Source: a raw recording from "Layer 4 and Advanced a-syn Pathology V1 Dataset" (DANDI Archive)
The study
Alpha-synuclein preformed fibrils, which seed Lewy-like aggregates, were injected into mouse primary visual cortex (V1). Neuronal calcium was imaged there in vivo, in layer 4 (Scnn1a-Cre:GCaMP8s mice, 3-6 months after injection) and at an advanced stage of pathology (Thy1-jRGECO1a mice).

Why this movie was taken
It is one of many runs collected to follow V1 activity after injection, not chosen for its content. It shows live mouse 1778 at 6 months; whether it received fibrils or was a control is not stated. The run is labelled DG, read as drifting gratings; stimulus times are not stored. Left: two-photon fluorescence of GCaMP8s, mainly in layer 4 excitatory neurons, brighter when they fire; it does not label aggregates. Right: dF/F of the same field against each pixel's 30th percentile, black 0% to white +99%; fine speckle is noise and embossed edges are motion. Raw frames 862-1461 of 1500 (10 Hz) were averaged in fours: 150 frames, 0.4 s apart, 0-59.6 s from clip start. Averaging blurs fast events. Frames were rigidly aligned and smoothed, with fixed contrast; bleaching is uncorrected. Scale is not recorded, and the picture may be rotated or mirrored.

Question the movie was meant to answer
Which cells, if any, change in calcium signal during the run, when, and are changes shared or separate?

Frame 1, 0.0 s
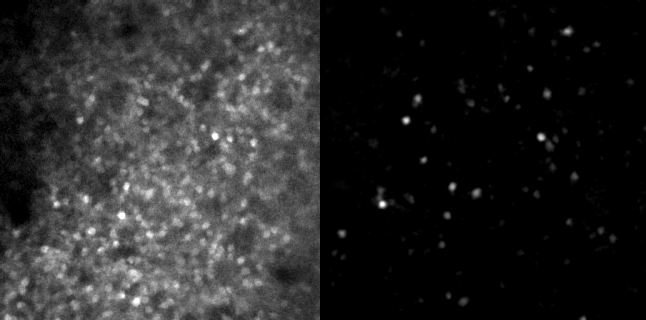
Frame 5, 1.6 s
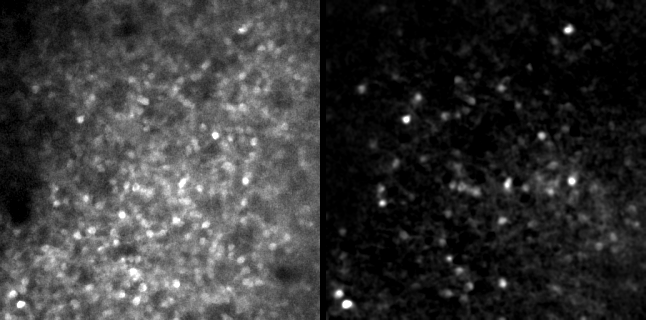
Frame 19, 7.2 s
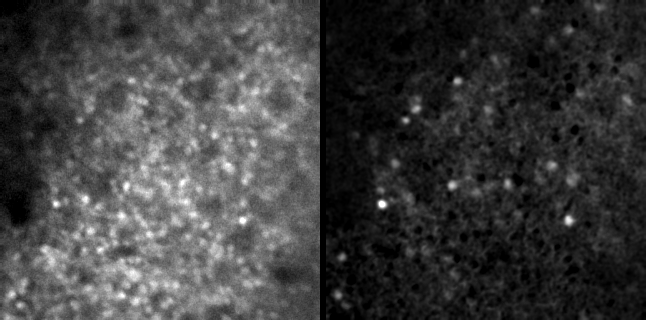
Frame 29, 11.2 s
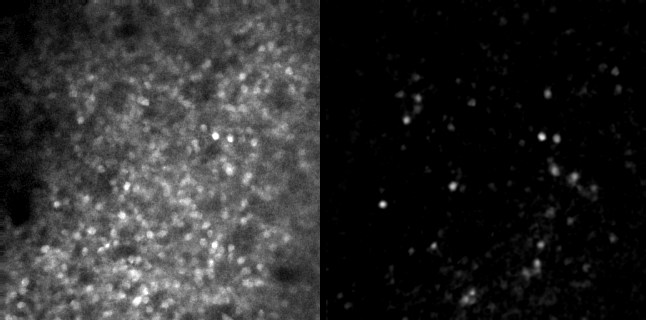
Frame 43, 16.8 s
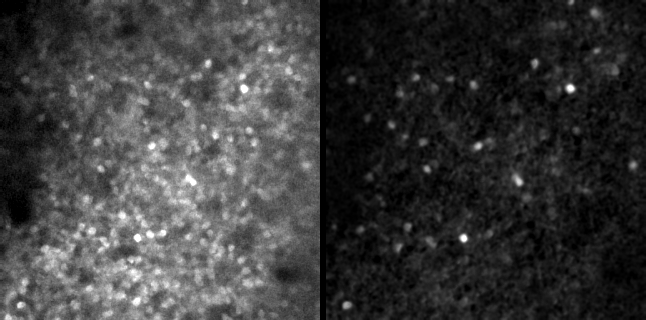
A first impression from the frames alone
The active set at 0 s largely reappears at 10.0-11.6 s. Frames: comparing positions, about seven or more of the somata above baseline at 11.2-11.6 s match somata active at 0.0 s. They include the left pair member, the upper-left cells, the left soma and the cell just left of centre. Several (the cell right of centre in the upper field, the cell just left of centre, the pair member) are weak or absent at 3.2-4.8 s while others dominate. The notes treated these as separate recruitments and did not link the two moments. Inference: layer 4 returned to a previous population state about 11 s later, through a repeated or similar grating, a spontaneously recurring ensemble or a return to the same behavioural state. Caution: both frames have a low background and the second follows a focal shift, so a shared focal plane could favour the same cells. However, the sharp low-background frames at 21.2 and 24.4 s show mostly different cells.

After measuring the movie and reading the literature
Opening cell pattern partly returns; most stayed on
In this one clip of mouse visual cortex, 9 of 21 nerve cells active at 11 seconds had also been active at the start, but only 1 of those 9 clearly switched off in between, while the others stayed at least partly on.

The cause cannot be tested: stimulus times, behaviour and treatment group are not stored. What follows is one event in one clip.

The reader proposed that the population lit at 0 s reappears at 10-11.6 s. The overlap is real: 9 of 21 cells active at 11.2-11.6 s were among 25 active at the start, and similarity to frame 1 falls to 0.46, climbs to 0.73 at 10.0 s and is near zero by 13.2 s, well above circularly shifted traces.

'Reappears' overstates it. In the sharper frames, only 1 of the 9 shared cells switched off and came back, the left member of the pair; 3 fell to roughly 40-50%, and 5 stayed at 75% or more. A second cell seemed to reach baseline, but only in blurred frames. Dips fell at different times, so there was no collective off and on.

A graded return does exist. Among 80 cells active in the first 12 s, those that declined most tended to rise most at 9-10 s (rho 0.68); over all cells the value, 0.42, exceeds every one of 88 later reference frames (maximum 0.35). It is incomplete: 7 of 20 clear decliners rose, while 30 of 37 risers had not declined.

Focus does not explain the main effect: the match peaks in bright, mostly blurrier frames, and later focus-matched or dark frames do not resemble frame 1. But frames 1, 29 and 30 are equally sharp and silent regions show a weaker version (rho 0.24-0.33), so part of the 11.2-11.6 s resemblance may be optical; with the 8 steadiest cells removed, that rebound's interval just touches zero.

Data handling matters. Four-frame averaging and indicator decay (measured fall of 1.8-4 s) can make intermittent firing look sustained, so 'stayed on' refers to fluorescence. The excerpt starts mid-run, so frame 1 may be the tail of an earlier response. The 30th-percentile baseline sets the display; I recomputed my own, also at the 30th percentile of the clip. Single-plane imaging cannot separate small depth changes.

Best reading: one slowly evolving active set, with a partial return of its opening pattern near 9-10 s, then replacement from about 12 s. A similar grating is the leading candidate for the return, by inference: a weak 4-s rhythm tops the brightness spectrum in 3 of 5 grating runs, but main-movie onsets are not locked to it. Ongoing activity or arousal remains open, since this mouse's spontaneous run shows a stronger rebound; 3 of 5 other movies exceed their null.

Recurring V1 ensembles are established (PMC8376248, opened). Nothing here is tied to synuclein.

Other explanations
(1) Similar grating recurring (about 50% as cause of the partial return; inference). For: 4.0 s is the top period of whole-field brightness in 3 of 5 grating runs (main, second 1778 run, 1085) and not among the top four in the spontaneous run. Against: weak (10-20% of power), absent from the top periods of the other 2 grating runs; cell onsets are not significantly 4-s locked in main (R 0.18, null p95 0.24), at the null limit in 1085 (0.33 vs 0.33) and marginal in 1780 (0.22 vs 0.21). (2) Arousal, running or spontaneous ensemble (about 30%). For: the spontaneous run of this mouse has a stronger rebound (0.55, null max 0.17). Against: nothing measurable here; no behaviour stored. (3) Focal plane, blur or low background (about 15% as main cause). For: frames 1, 29 and 30 are all at relative sharpness 0.193, near the clip's early maximum; inactive ROIs share part of the effect; activity and static similarity correlate 0.44 over all pairs >=8 s apart. Against: the match peaks at frames 24-27, which are brighter and mostly blurrier (0.164-0.181); over frames 4-30 activity and static similarity do not correlate (-0.04); 7 later frames with static similarity >=0.93 have activity similarity <=0.06; 6 later dark frames are <=0.22. (4) Chance: similarity beats shift nulls, though these break modulation common to all cells. (5) Display: dark panels at 0 and 11.2 s hide weak cells and exaggerate the match (inference).

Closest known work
Nearest paper opened: PMC8376248 (passages): frame-by-frame Jaccard similarity of V1 population vectors in awake mice identifies recurring ensembles, spontaneous and evoked. Same: cell sets recur in V1 calcium imaging. Differs: layer 2/3, binarised activity, many recurrences, known stimulus. Left as new: only that one partial return is seen in one layer 4 clip, with most members sustained. PMC8643497 (passages opened): PFF-seeded mice, S1 layer 2/3, increased activity and whisking-related correlations; no recurrence analysis in the passages read. Abstracts only: PMC8397766 (V1 grating responses stable across sessions), PMC11015011 (visual ensembles), PMC6971207 (layer 4 imaging with gratings).

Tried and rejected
Focus as sole cause; neuropil weight 0 to 1.1 gives the same pattern; residual xy shift at most 0.5 px; saturation 0.1% of left and 0.02% of right pixels; dominant cells: without two, similarity 0.57, without four 0.51. Clean 4-s locking of onsets in main: not significant. Same cells in this mouse's second run: no registration (r 0.007). Collective switch-off: not found. My first reading that two named cells reached baseline: withdrawn for (214,135), whose low was in blurred frames. Positive control: inserted repeat detected (max 1.09); the main movie itself yields only 2 of 118 reference frames, and shift nulls give up to 3 in two other movies.

